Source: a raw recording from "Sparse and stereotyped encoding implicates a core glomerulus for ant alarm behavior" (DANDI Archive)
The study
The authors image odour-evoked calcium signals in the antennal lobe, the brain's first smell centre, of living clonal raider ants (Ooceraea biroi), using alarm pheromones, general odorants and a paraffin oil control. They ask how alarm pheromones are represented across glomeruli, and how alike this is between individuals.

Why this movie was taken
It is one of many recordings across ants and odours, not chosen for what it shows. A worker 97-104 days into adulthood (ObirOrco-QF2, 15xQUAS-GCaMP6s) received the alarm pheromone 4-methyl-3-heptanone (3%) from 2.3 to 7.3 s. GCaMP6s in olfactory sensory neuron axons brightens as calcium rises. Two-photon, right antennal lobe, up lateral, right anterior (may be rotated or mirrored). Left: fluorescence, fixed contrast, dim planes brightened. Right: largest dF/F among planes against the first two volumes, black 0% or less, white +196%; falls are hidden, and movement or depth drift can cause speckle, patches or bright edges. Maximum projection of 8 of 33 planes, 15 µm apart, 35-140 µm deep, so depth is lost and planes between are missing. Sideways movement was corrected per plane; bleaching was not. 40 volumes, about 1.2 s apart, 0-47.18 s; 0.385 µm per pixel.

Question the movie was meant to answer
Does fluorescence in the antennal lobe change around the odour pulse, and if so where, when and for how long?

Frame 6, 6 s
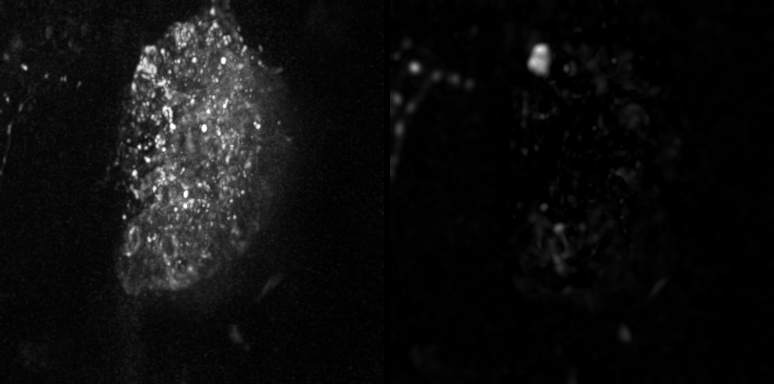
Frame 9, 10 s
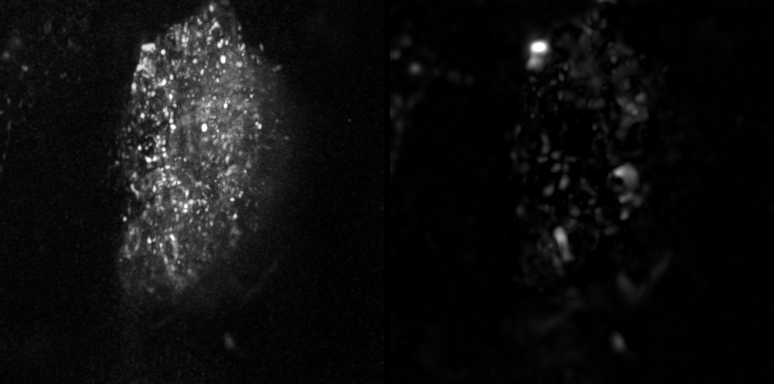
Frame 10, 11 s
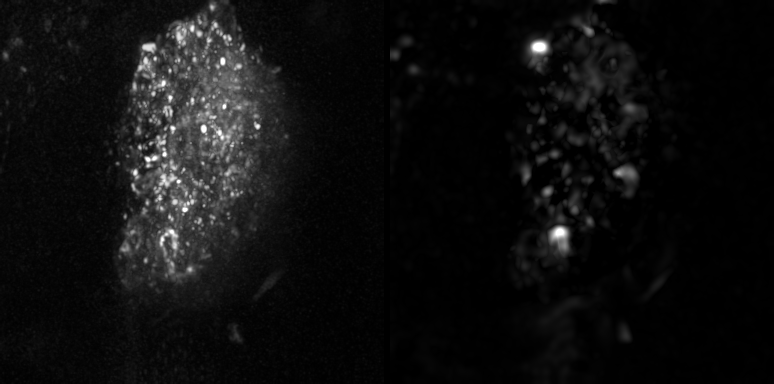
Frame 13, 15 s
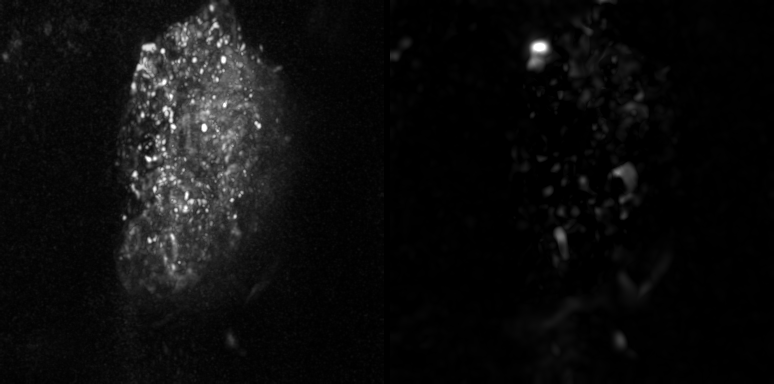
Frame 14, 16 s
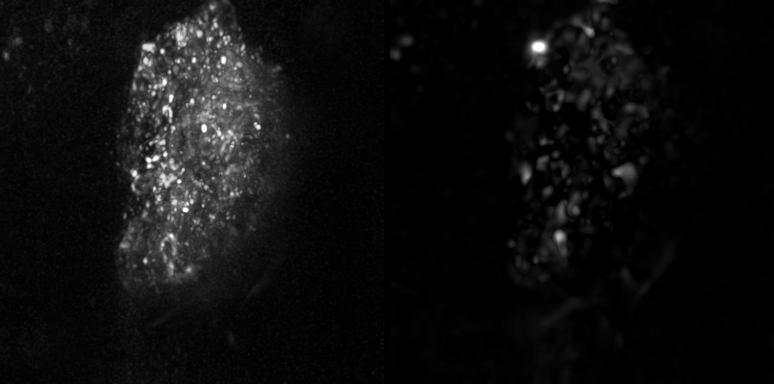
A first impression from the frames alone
Sensory-axon calcium signal outlasts a 5 s alarm pheromone pulse by about 40 s. Seen: absent at 4 s, present at 5 s, at the top of the scale by 7 s, still the strongest lobe signal at 47 s. It stays in place through three lobe-wide losses of speckle (29, 34, 41 s), and its saturated core shrinks gradually. Known: GCaMP6s normally decays within a few seconds after firing stops. Inferred: continued firing, pheromone retained at the antenna, slow terminal calcium clearance, or a depth offset added to a real response. A long signal could keep alarm information available after the odour has gone. Saturation hides the true peak and early decay.

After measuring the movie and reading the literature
Ant alarm-odour signal fades slowly after the pulse
In one recording of one ant, a small spot in the brain's smell centre stayed bright for about 40 seconds after a 5-second puff of alarm pheromone; a repeat in the same ant was too unsteady to settle it, and a spot in one other ant faded faster.

What could not be tested comes first. There is no calcium-insensitive reference, no paraffin-oil movie and no odour trace, and only 8 of 33 planes are shown, so full depth registration was impossible.

After a 5 s pulse of 4-methyl-3-heptanone, one small site on the lateral-posterior edge of this ant's antennal lobe brightened at about 5 s and was still about twice its baseline at 47 s, in both panels. This strong form occurs in 1 of 6 movies.

The flat plateau is produced by the processing or the raw data ceiling: the core is flat at grey level 223-224. Rim pixels that never clip peak near 12 s and decline with a time constant of about 48 s, leaving about half at the end. Could projection and drift have produced the tail? They contribute. The lobe looks steadily less like baseline, some drifting patches equal the late signal, and at 41 s, nearer baseline depth, the rim drops to 0.72 against 1.2-1.3 in its neighbours. They are unlikely to produce all of it: onset came while the lobe still resembled baseline, and depth-adjusted time constants remain 39 s for the rim and 57 s for the clipped core. The depth-matched frames alone give 64 +/- 28 s, so the rate is poorly known.

Repeats are mixed. In one other ant a glomerulus-shaped spot outlasts the pulse but fades faster, with a time constant of 23-33 s. In the same ant's second trial the matching site rises, but the lobe had already shifted, the signal drops out at times, and 2.3% of lobe patches equal its late value, so this is only suggestive. A third ant cannot be judged. The same ant given 6-methyl-5-hepten-2-one shows no sustained rise at that site.

The cause is inferred, not shown. Seven of nine dots outside the lobe go dark by 16 s, and another spot fades with a time constant of 12 s. That argues against simple indicator slowness, and less strongly against lingering odour. Continued receptor activity, retained pheromone and slow calcium removal remain open, and a role in alarm memory is untested.

The nearest opened paper is the group's sister study, which integrates the whole tail and reports slower decline for another odour in an alarm glomerulus. The source paper was not available and may plot this response. Post-odour activity in insect olfactory neurons is known. What is left is one long example of a known kind.

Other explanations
1. Depth drift alone, about 8%. For: growing speckle, falling correlation, lower value at frame 35, and drift patches elsewhere that equal the late value. Against: abrupt onset near baseline depth; depth-adjusted tau 39-57 s.
2. Clipping makes the flat top: near certain for the plateau shape, but not for persistence, since the unclipped rim is also slow.
3. Lingering odour: no odour trace exists here. Against: 7 of 9 dots outside the lobe are near zero by 16 s in the same movie, and a spot at (172,230) falls with tau 12 s. Those may be less sensitive neurons, so it stays open. The other 2 of 9 dots persist, which may be drift or slow axons.
4. Indicator kinetics alone, about 10%: the fast dots and the 12 s spot carry the same indicator, but may have lower calcium.
5. Chance spontaneous activity, about 4%: the same-ant repeat is suggestive against it, not decisive.

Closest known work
Nearest: PMC11265976 (opened): same species, line, indicator, pheromone and 5 s pulse; slow decline in PGb to 3-hexanone in old ants; whole-tail integration. Left as new: only the long tail for 4-methyl-3-heptanone at 3% in one recording, and the source paper may already plot it.
PMC2841603 (opened, passages): Camponotus projection neurons return to baseline over several seconds, sometimes with a prolonged tonic part. Second-order cells, shorter.
PMC4994068 (opened, passages): fly sensory neurons fire on after strong odour pulses; authors leave lingering odour open. Seconds.
PMC5960692 (opened, passages): fly sensory axons show post-odour calcium for seconds.
PMC4177743 (opened, passages): fly pheromone neurons without SNMP1 fire for minutes; wild type stops in about a second. Mutant.
PMC6038709 (opened, passages): blocking a calcium exchanger slows calcium decay in fly olfactory neurons. Candidate mechanism only.

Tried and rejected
Plateau height from the fluorescence panel: clipped at 223-224. Two-frame depth-matched tau of 28 s: not supported by 14 matched frames, 64 +/- 28 s. Fits with a free offset: degenerate in the main movie. Lobe image components as the cause of core variation: |r| <= 0.24. 'Lower compartment' at (60,146): flashes in frames 6 and 8 as the visible plane changes, no sustained rise. Same-ant repeat as firm confirmation: rejected, drift can give its late value. Searches for supersustained fly and ultra-prolonged mosquito responses did not return those papers, so they are not used.

